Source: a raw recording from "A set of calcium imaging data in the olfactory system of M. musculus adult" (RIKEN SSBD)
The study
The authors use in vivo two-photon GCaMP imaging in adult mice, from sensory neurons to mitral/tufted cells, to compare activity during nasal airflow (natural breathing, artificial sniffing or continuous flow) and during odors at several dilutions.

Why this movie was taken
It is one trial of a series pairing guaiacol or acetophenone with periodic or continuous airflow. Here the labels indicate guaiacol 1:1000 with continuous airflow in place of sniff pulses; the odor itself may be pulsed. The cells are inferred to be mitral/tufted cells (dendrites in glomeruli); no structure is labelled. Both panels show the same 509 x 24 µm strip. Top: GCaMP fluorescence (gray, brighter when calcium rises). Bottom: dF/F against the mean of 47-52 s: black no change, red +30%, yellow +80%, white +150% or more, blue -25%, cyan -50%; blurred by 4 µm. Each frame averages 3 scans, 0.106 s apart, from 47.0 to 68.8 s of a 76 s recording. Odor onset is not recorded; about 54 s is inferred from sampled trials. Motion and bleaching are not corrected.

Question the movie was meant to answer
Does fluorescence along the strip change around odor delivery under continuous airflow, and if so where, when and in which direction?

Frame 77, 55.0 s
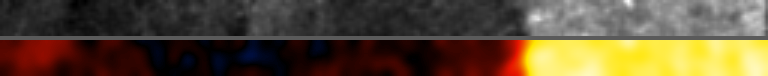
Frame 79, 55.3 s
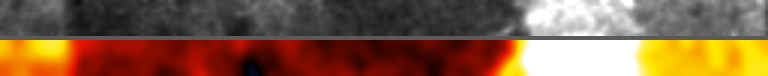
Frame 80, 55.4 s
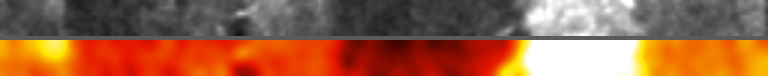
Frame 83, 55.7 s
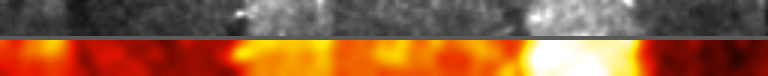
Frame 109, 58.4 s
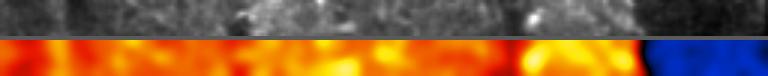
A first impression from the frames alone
One glomerulus flips from fast excitation to long, beat-free suppression and recovers before its neighbour. The outer unit starts rising slightly before its neighbour and reaches about +105% at 55.0 s. It is below baseline by 56.1 s, after a single peak, and shows no 0.6 s beat while the adjacent glomerulus still passes +150%. It is lowest near 62 s, then is back near baseline around 66.9 s, while the neighbour, suppressed about 5 s later, stays 10-14% low. Lateral inhibition, lost receptor input (block or antagonism after brief activation) or after-hyperpolarisation could each explain it. The lack of even small beats favours a blocked input or strongly shunted dendrites over simple subtraction, but this is inference.

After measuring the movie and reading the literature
One odor silences a glomerulus that follows airflow
In three of three guaiacol trials, apparently from one mouse, one smell-relay unit brightened once, then stayed dark and pulse-free for about nine seconds; in the one trial with rhythmic airflow its usual beat to each air puff vanished too, whereas in three of three acetophenone trials it kept pulsing during the odor.

What cannot be decided comes first. No sensory-axon or glutamate signal, dilution series or drug test exists here, so why the unit falls silent is untested. Everything concerns one unit in what looks like one mouse.

Mitral and tufted cells carry smell signals from the bulb, and many also follow plain airflow (PMC13116878). The strip's outer unit (O) is presumed to be their dendrites in one glomerulus.

Seen: in 3 of 3 guaiacol trials O brightens once, goes below baseline within about 1.2 s and returns near baseline before its neighbour N, which stays low to the excerpt's end. From the third to the tenth odor pulse, 24 of 24 produce no O beat; the second is uncertain in two trials because it falls on the decay. In the single periodic-airflow guaiacol trial (136) O's airflow beat is absent for 15 of 15 pulses and regrows from about 64.6 s. In 3 of 3 acetophenone trials O pulses throughout the odor. The same averaging and blur preserve those beats, and image shifts stay under a micrometre, so processing or lateral drift did not produce the silence.

Against a simple contrast, acetophenone also has an after-effect: O dips in all three trials, and in 132 it misses one airflow beat and regrows over about three. Guaiacol's silence is longer, deeper and begins during the odor; it is not wholly unlike.

The first reader's preference for blocked input is partly supported. O falls to similar floors from resting levels differing threefold, its single response declines more slowly than after acetophenone or airflow in 3 of 3 trials, and N fades pulse by pulse in 136. But O's first peak is no larger than an airflow beat, so overdrive is not visible; its early timing also occurs with acetophenone; N fades early in 136 only; and stepwise regrowth is shared with 132.

Inhibition driven continuously by N is unlikely, since in 136 N is below baseline from 58.1 s while O stays silent six seconds more. Long-lasting or unseen inhibition remains possible. I put failing excitatory input at about 45% and inhibition of the dendrites at 35%.

The nearest paper opened, PMC8059884, reports stronger glutamate adaptation and weaker inhalation coupling at higher concentration, biphasic responses, and suppressed output usually matched by suppressed glutamate. What remains is one example of an airflow beat lost beyond the odor. It is a new case of a known kind as far as I could read. The probable source, Iwata et al. 2017, was not available, and the 'Fig8-S8' name suggests it plots these trials.

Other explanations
1. Inhibition of O's mitral/tufted dendrites by other glomeruli or its own periglomerular cells: about 35%. For: a floor and a post-odor dip fit inhibition; suppressive calcium signals are more frequent than suppressive glutamate in anesthetized mice (1.8% vs 0.7% of pairs, PMC8059884). Against N as the sole ongoing source: in 136 N is below baseline from 58.1 s while O is silent to about 64.5 s (1 of 1 such trial); long-lasting inhibition triggered early by N is not excluded. Against total activity: B and D are strongly active in 3 of 3 acetophenone trials while O beats. Unseen glomeruli untested.
2. Guaiacol directly lowers receptor activity, the first peak being an airflow or valve pulse: about 12%. For: peak size equals an airflow beat; the early first beat in 136 (0.12 s) is matched by acetophenone in 132 (0.10 s), so it does not prove excitation by guaiacol. Untested.
3. After-hyperpolarization: about 5%. O tolerates repeated equal peaks, though it does dip after acetophenone.
4. Artefact: about 3%. Three-scan averaging gives 0.106 s frames, about 5.7 per 0.6 s beat, and the same processing shows O's beats in 132, 129, 130 and in 136 before odor, so averaging cannot erase them. 4 um blur affects borders only. The 47-52 s baseline shapes percentages, but absolute gray values show the same. The excerpt ends at 68.8 s, so N's recovery is not seen. A 24 um strip cannot show the rest of the glomerulus or unseen neighbours. Drift (at most 0.66 um) does not explain a unit-specific step. Axial motion is excluded only indirectly, by texture and unchanged neighbours' borders; texture correlation does fall at the trough (0.62 in 136), as expected when signal is low.

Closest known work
PMC8059884 (passages opened) is nearest. Same: glomerular glutamate becomes strongly adapting and less inhalation-coupled at higher concentration; biphasic responses in 3.5% (26/748) of pairs; suppressed output nearly always accompanied by suppressed glutamate. Differs: other odors and sensors. Left as new, from one unit and one periodic trial: loss of an existing airflow beat that outlasts the odor; not seen in the passages I read.
PMC11908152 (passages opened): non-monotonic M/T glomeruli attributed to inhibition, said not to be rapid adaptation; supports rival 1.
PMC13116878 (passages opened): airflow drives about 50% of glomeruli in sensory axons and, citing Iwata 2017, mitral dendrites in 80%.
PMC7335155 (passages opened): antagonism and inhibitory responses in sensory neurons; mixtures.
Lecoq et al. 2009, PMC6666444: tried, not openable; a lead from title and citations only. Inagaki et al. 2020: citation only, not opened.

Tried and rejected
Rejected: lateral drift; saturation; averaging or blur erasing beats; N as the sole ongoing inhibitor (136); total activity as inhibitor (acetophenone); O's lead over N as guaiacol-specific; early first beat in 136 as proof of guaiacol excitation; residual O modulation in 133/134 as a real beat (r 0.49 and 0.31, slope 0.011, consistent with optical bleed).
Withdrawn on checking: 'acetophenone leaves the airflow beat intact', because 132 misses a beat after the odor; and stepwise regrowth as evidence specific to input loss.
Not possible: true dF/F, axon or glutamate signal, dilution series, drug block, other animals.

